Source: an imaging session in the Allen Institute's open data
# A motor cortex neuron that kept its burst but lost its reliability

When a mouse must earn water with the activity of one cortical neuron, that neuron usually grows more active and the mouse gets better. In this session it went the other way. The chosen neuron won 14 of 16 early trials, produced no full burst for more than three minutes, and then returned as an occasional performer. It could still burst to about its original height. What changed most was how often it did.

Around reward, other cells rose in a consistent order over about three seconds, from the approach of the water to the end of drinking. The sequence had one fork: a cell near its end switched on either half a second after the reward or more than a second later, although licking was alike in both cases. In this small piece of cortex, the order of activity around a reward was stable, while the start of the event that earned it was fragile.

## The circuit and the task

Layer 2/3 of primary motor cortex is a network of interconnected excitatory neurons. It receives input from sensory cortex and thalamus and feeds the deeper cells that send commands out of the cortex. Here 21 of its neurons, picked by the experimenter at a depth of about 125 micrometres, were imaged 19 times a second in a 16-week-old female mouse. The cells made the calcium indicator GCaMP6s under a promoter for excitatory neurons. Activity is given as the percentage by which a cell brightened above its resting level, uncorrected for background glow, and "active" means above 50%. The indicator is slow, so a "burst" means a large calcium rise, presumably from many spikes.

One cell, the conditioned neuron, controlled a motorised water port. After a start tone, the port stepped towards the mouth whenever the cell's brightness exceeded a threshold. Nine steps within ten seconds brought it to the reward position, where a lick released water. The mouse completed 70 trials in 17 minutes and was rewarded on 30. The experimenter lowered the threshold after two failures and then left it fixed. A few minutes of rest had been recorded beforehand. The records do not say how much training the mouse had had.

Every trial ended with a period of blue light, logged as photostimulation and typically 2.5 seconds long, during which the microscope was blind. A virus had been injected seven weeks earlier, but the records do not name it. The light may therefore have acted on the circuit, and there were no trials without it for comparison.

From other work, the usual course is known. Across 78 sessions in ten mice, success rose over the first 40 trials and the conditioned neuron's response roughly doubled, while most surrounding cells changed little (Daie and colleagues, 2026, bioRxiv preprint, PMC12991118). The measurements below come from this one session.

## Bursts became rarer but largely kept their height

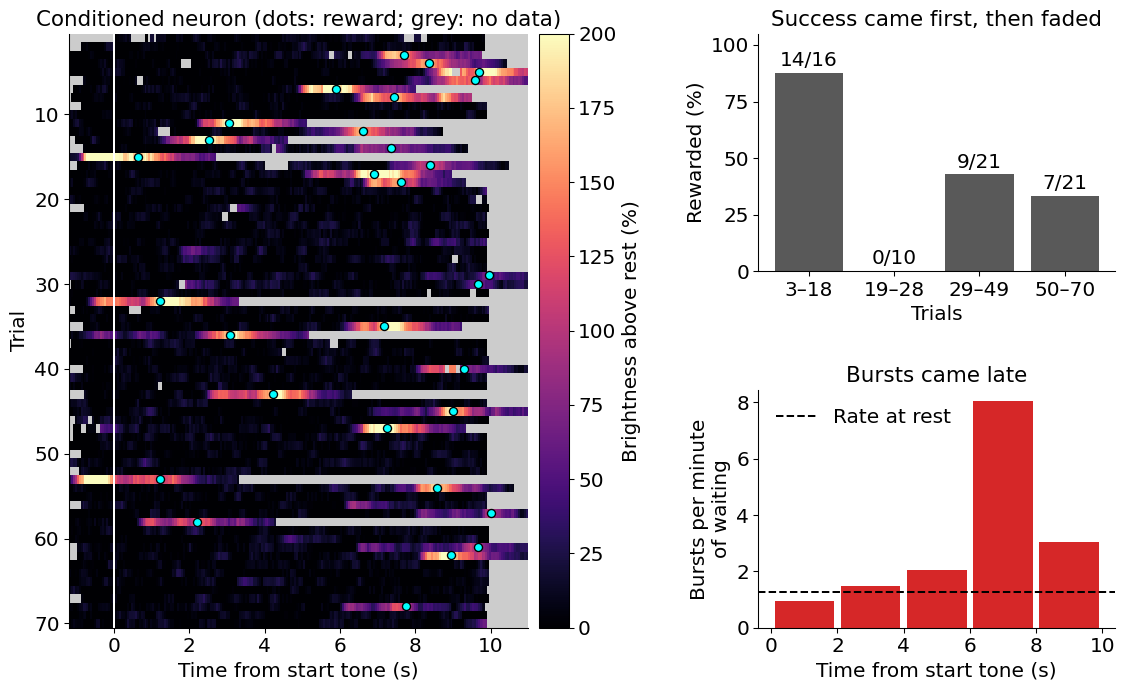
The conditioned neuron stayed near rest most of the time and brightened abruptly. On rewarded trials its median peak was 180%, with a range of about 60% to 300%. A full burst, meaning a rise above 80%, occurred on 28 of the 30 rewarded trials and on one of the 40 failures. Reward typically followed 1.3 seconds after the burst began. The tongue first touched the port at least 0.6 seconds after burst onset, so contact did not start the burst, although licks into the air would have gone undetected.

The neuron earned water on 14 of trials 3 to 18, on none of the next ten, and on 16 of the remaining 42. So sharp a drop arose in about one in a thousand random reorderings of the trials. Yet the median peak was 177% for the first 14 rewards and 184% for the last 16. There were signs of weakening. The average in the last second before reward fell from 134% to 100% (p = 0.03), partly because two later rewards came without a full burst, and the last seven rewards had a median peak of only about 130%.

The cell evidently remained able to fire strongly. A likely explanation is that it was driven by a discrete event in the wider network, and that this event became less frequent. The early success need not have been learning, since it began on the very trial on which the threshold was lowered.

## The neuron ignored the tone and tended to burst late

The start tone evoked no detectable response in the conditioned neuron, perhaps by design, since the study cited above chose cells with weak tone responses. Among the other 20 cells, none responded clearly in the first second either. During the first five seconds of a trial, bursts began at a rate of 1.2 per minute of waiting, about the same as during rest, which held only four bursts. In the last five seconds the rate was 5.1 per minute (6 bursts against 20; p = 0.0006). It peaked between six and eight seconds. The median onset was 6.3 seconds after the tone, whether the previous trial had been rewarded or not, which argues against a simple pause after drinking.

An internal sense of elapsed time could produce this delay, but there is a plainer candidate. The lowered threshold lay so close to the cell's resting brightness that measurement noise crossed it in about 4% of images. The port therefore crept forward even when the neuron was quiet, by an average of 3.9 of the nine steps on failed trials. The port's position predicted bursts at least as well as elapsed time did, and the two could not be separated.

One guess is that the creeping port prompted the mouse to act, the action excited the neuron, and the neuron pulled the port the rest of the way. That cannot be the whole account, because three winning bursts began before the tone, outside the period in which the cell could move the port. Slow recovery from the preceding blue light is a further possibility.

## The burst belonged to a group, most of which stayed active without it

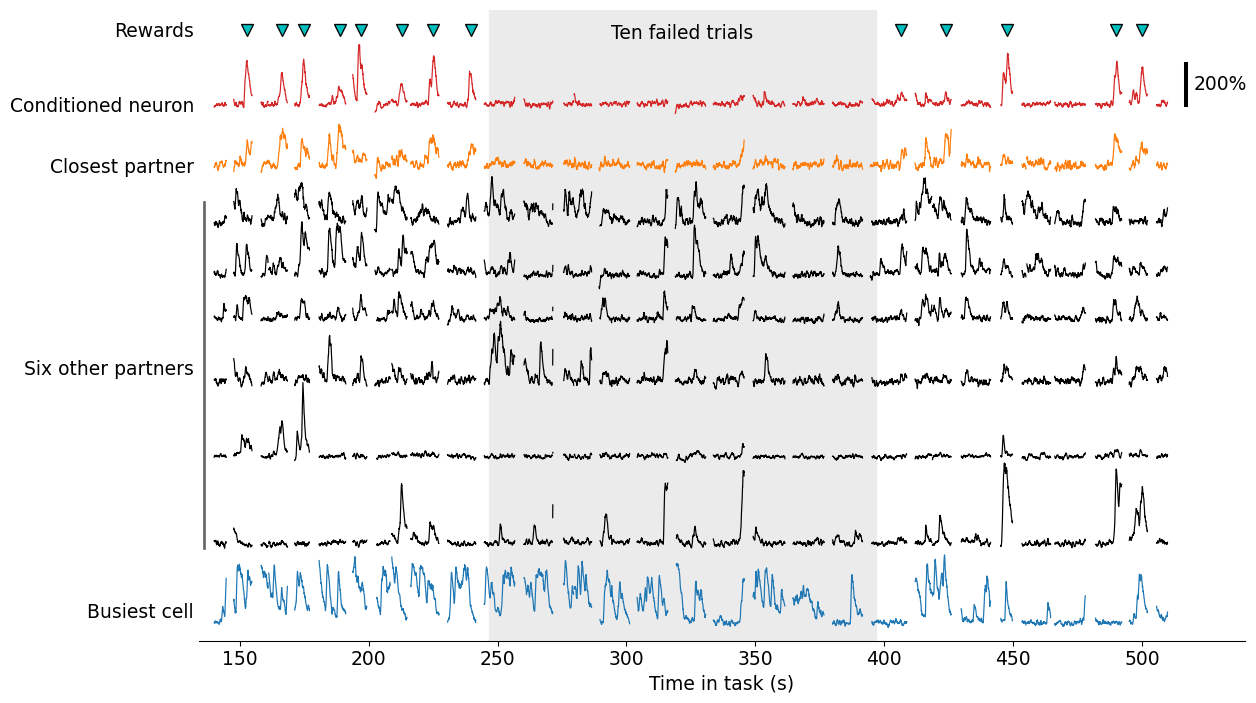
Seven other cells rose, on average, with the conditioned neuron before reward. Its closest partner joined 21 of the 27 bursts whose onset could be timed cleanly. No cell reliably rose in the half second before burst onset, so the sample contained no clear trigger. Together, the other 20 cells predicted 39% of the variance in the conditioned neuron's activity on trials held out from the prediction. They added nothing to what timing relative to reward predicted alone, so they need not be connected to it.

Some of this organisation predated the task. Pairs of cells that fluctuated together at rest tended to do so during the task (rank correlation 0.47 across all pairs). The conditioned neuron's one large burst at rest coincided with activity in several of its later partners, although its three smaller ones were nearly solitary.

For 204 seconds, spanning the ten consecutive failures shown above, the conditioned neuron produced no full burst. Its closest partner was active for only 1% of those trials' duration, but it had been almost as quiet, at 2%, between bursts in the successful period. It rose on 29 of the 30 rewards, including both without a full burst, so it may simply accompany the port's arrival. Five of the other six partners carried on. The six were active 13% of the time during the failures, against 17% between the earlier bursts. The busiest cell in the sample was active 80% of the time in the successful period and 73% during the failures. The cortex had not simply shut down.

Nor had the conditioned neuron drifted out of view. Its resting brightness stayed within about 3% of its earlier value. The image did shift by about 5 micrometres midway through the silence, probably a correction by the experimenter, but full bursts did not resume for another two minutes.

These cells may share overlapping inputs, with several responding to a broad range of actions or states and the conditioned neuron and its closest partner needing a narrower one. The mouse may have kept trying during the silence, but with the wrong action. That is a guess, because its limbs were not measured.

## Fifteen cells rose in a stable order around reward

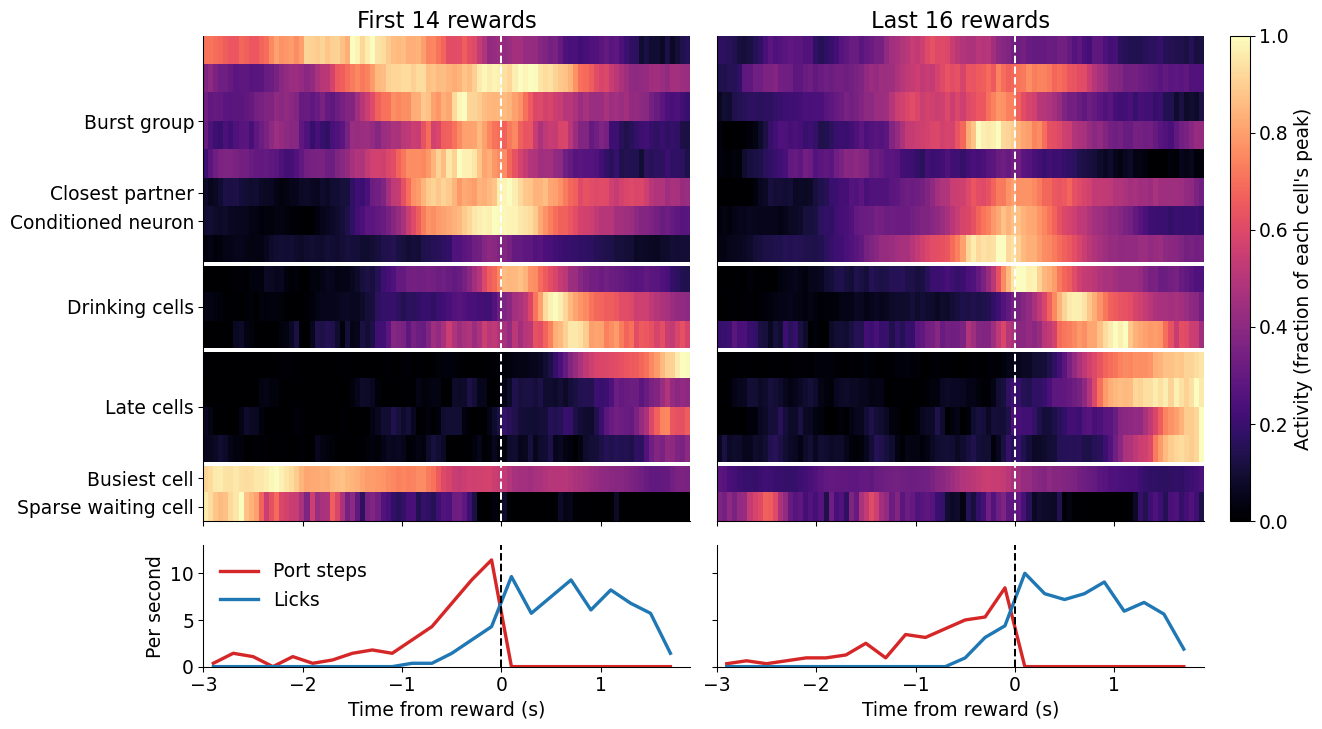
Each row above is one neuron, in the same position for early and late rewards. Fifteen of the 21 cells clearly brightened around reward, by at least 20 percentage points more than at randomly shifted times. The sequence is an average: a typical reward engaged ten of the 15, and only four were active on nearly every reward.

The cells fell into three loose stages. The eight cells of the burst group reached half their peak between about 1.5 and 0.7 seconds before reward, as the port came in. Three drinking cells followed, between 0.2 seconds before and 0.3 seconds after reward. The first of these rose at about the time of the first lick. Four late cells reached half their observed peak between 0.75 and 1.4 seconds after reward. Licking usually ended at about 1.5 seconds, and most of the late cells were still brightening when the blue light interrupted the view.

The stages survived the collapse in performance. The cells' timings for the first 14 and last 16 rewards agreed with a rank correlation of 0.84, and the typical cell shifted by only 0.2 seconds. Across all 21 cells, the median correlation between early and late response shapes was 0.90. Sizes varied more. One member of the burst group tripled its response, from 38% to 119%, and another fell from 53% to 15%, though among 21 cells either could be chance.

Brain motion is an unlikely source of the sequence. Sideways displacement, sampled about once a second, was nearly always under 1.5 micrometres apart from slow drift. Depth changed by about 3 micrometres across a reward, but equal shifts at other times left the conditioned neuron and the strongest drinking and late cells within 4% of rest. Two bright cells that took little part changed by only 5% around reward, which also limits any shared background glow. Motion did account statistically for 20% of the conditioned neuron's variance, which suggests that the body moved during bursts.

The sequence probably follows a chain of acts: preparing for the port, licking, and settling afterwards. It need not be a chain of connections between these cells. Brain-wide recordings show that movement signals are widespread and are stronger in motor-related regions (Nature Neuroscience, 2025, PMC12779545).

## One cell answered every reward almost identically

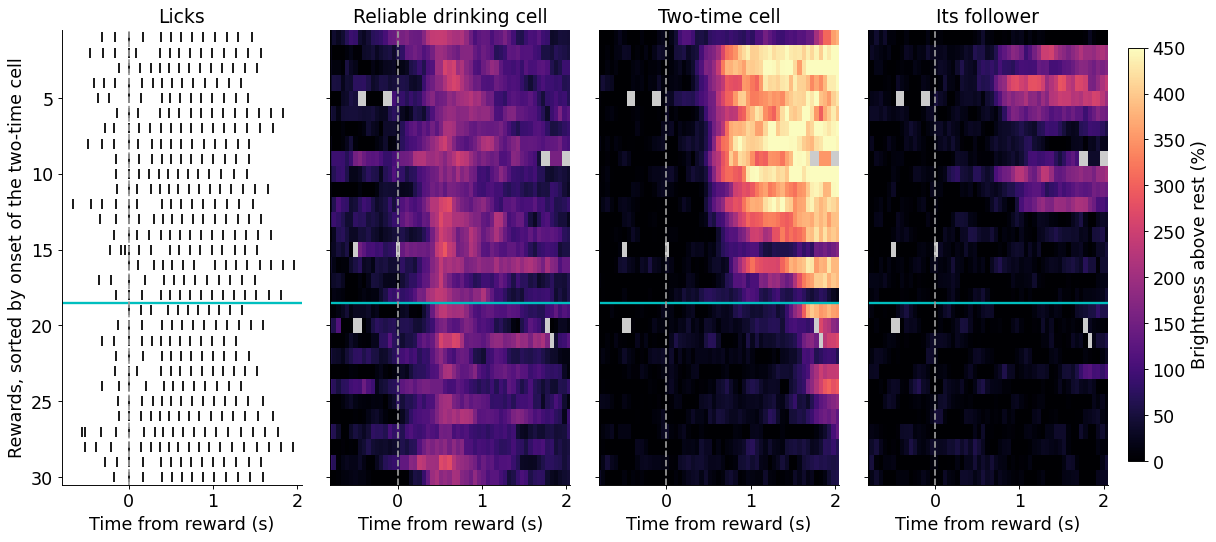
One drinking cell, in the second panel, was the steadiest neuron in the sample. It responded to all 30 rewards and peaked about 0.6 seconds after the water came. Its response averaged 173%, never fell below 110%, and had a standard deviation of only 17% of its mean. Early and late rewards gave 173% and 174%. The cell was almost silent at rest, and during trials it never exceeded about 70% more than three seconds away from a reward.

Two rewards provided a natural control. On those trials the port crept in at the last moment, and the conditioned neuron rose by only about 60%. The drinking cell still responded, with 196% and 148%. It therefore did not need the full burst, and was probably driven by input related to the mouth or the water.

Reward-related activity is known in mouse motor cortex, including in its excitatory cells while a reward is new (eLife, 2022, PMC8856656). This cell could supply a dependable local signal that an attempt has succeeded. However, the mouse almost never licked the port without receiving water, so a reward signal cannot be distinguished here from one for licking or swallowing.

## Another cell switched on at one of two times

The most unusual neuron, in the third panel, often brightened by about 400% after reward, but it did so on two schedules. On 18 rewards it switched on early, at a median of 0.5 seconds, in the middle of licking. Fifteen of these early responses were large. On nine rewards it waited until a median of 1.7 seconds, about 0.2 seconds after the last lick. On three it had not started when the view was lost. No large rise began between 1.0 and 1.4 seconds.

Licking did not distinguish the two cases. The mouse made an average of 12.6 licks in the two seconds after reward on early trials and 12.3 on the others, and the bouts ended at almost the same time. The size of this cell's response was also unrelated to the wait for reward, the previous outcome or time in the session. Early onsets occurred on 8 of the first 14 rewards and 10 of the last 16.

The fork extended to other cells. A follower, in the fourth panel, responded during the second after the first cell's early onset on 10 of those 18 trials, and in the same period on none of the other 12. It was not merely catching light from the first cell: it stayed nearly silent on the first six early trials, then joined 10 of the next 12. A third late cell was also more active on early trials, 50% against 13%.

A plausible guess is that these cells accompany a second action, such as repositioning a forelimb, which the mouse either began while drinking or postponed until it had finished. Whatever the cause, the smooth rise in this cell's average response conceals two different kinds of trial.

## Waiting activity ebbed at reward and faded over the session

Two cells were often active while the mouse waited: the busiest cell and the top row of the sequence figure. Over the first 14 rewards, between a few seconds before water and the end of licking, they dimmed from 176% to 68% and from 76% to 18%. A third, sparse cell also dimmed, but was active before only four rewards. The second cell faded almost as much from an active start on failed trials, so only the busiest hints at an effect of reward. Local inhibition or the withdrawal of input could explain it, and calcium imaging cannot tell which.

Before the last 16 rewards, the two cells' waiting activity was only 43% and 20%, and drinking barely lowered it. The busiest cell now brightened as the port arrived, where earlier it had dimmed, but its lower starting level accounts for the reversal. Its active time fell from 80% in the successful period to 32% after the ten failures. The decline began midway through them, near the image shift, yet its resting brightness and largest rises were unchanged, which argues against lost focus. Waning arousal is one guess.

The busiest cell also carries a hint about the light. It was active 8% of the time at rest and 49% across the task. It had already reached 36% in a short recording before the task, which is labelled stimulus-free but contained similar blind periods and presumably the light. Light, arousal or the passage of time could each explain the rise.

## What this session suggests

These neurons kept their places around reward while the mouse's success fell by more than half. The conditioned neuron could still reach its peak, the steadiest drinking cell kept its response, and the sequence kept its order. What varied was whether the burst began at all, how active the waiting cells were, and which cells joined in.

That pattern fits a circuit whose established activity patterns are selected by inputs from elsewhere, although it does not exclude local change. Why the burst faltered remains open. Mice are known to pass between performance states that track arousal and movement (Cell Reports, 2024, PMC11016285), and waning thirst could contribute, although this mouse licked promptly whenever the port arrived. The unidentified light treatment could also have interfered with learning. With one mouse and 21 hand-picked cells, the session shows that a neuron can remain capable of a rewarded burst while producing it much less dependably.

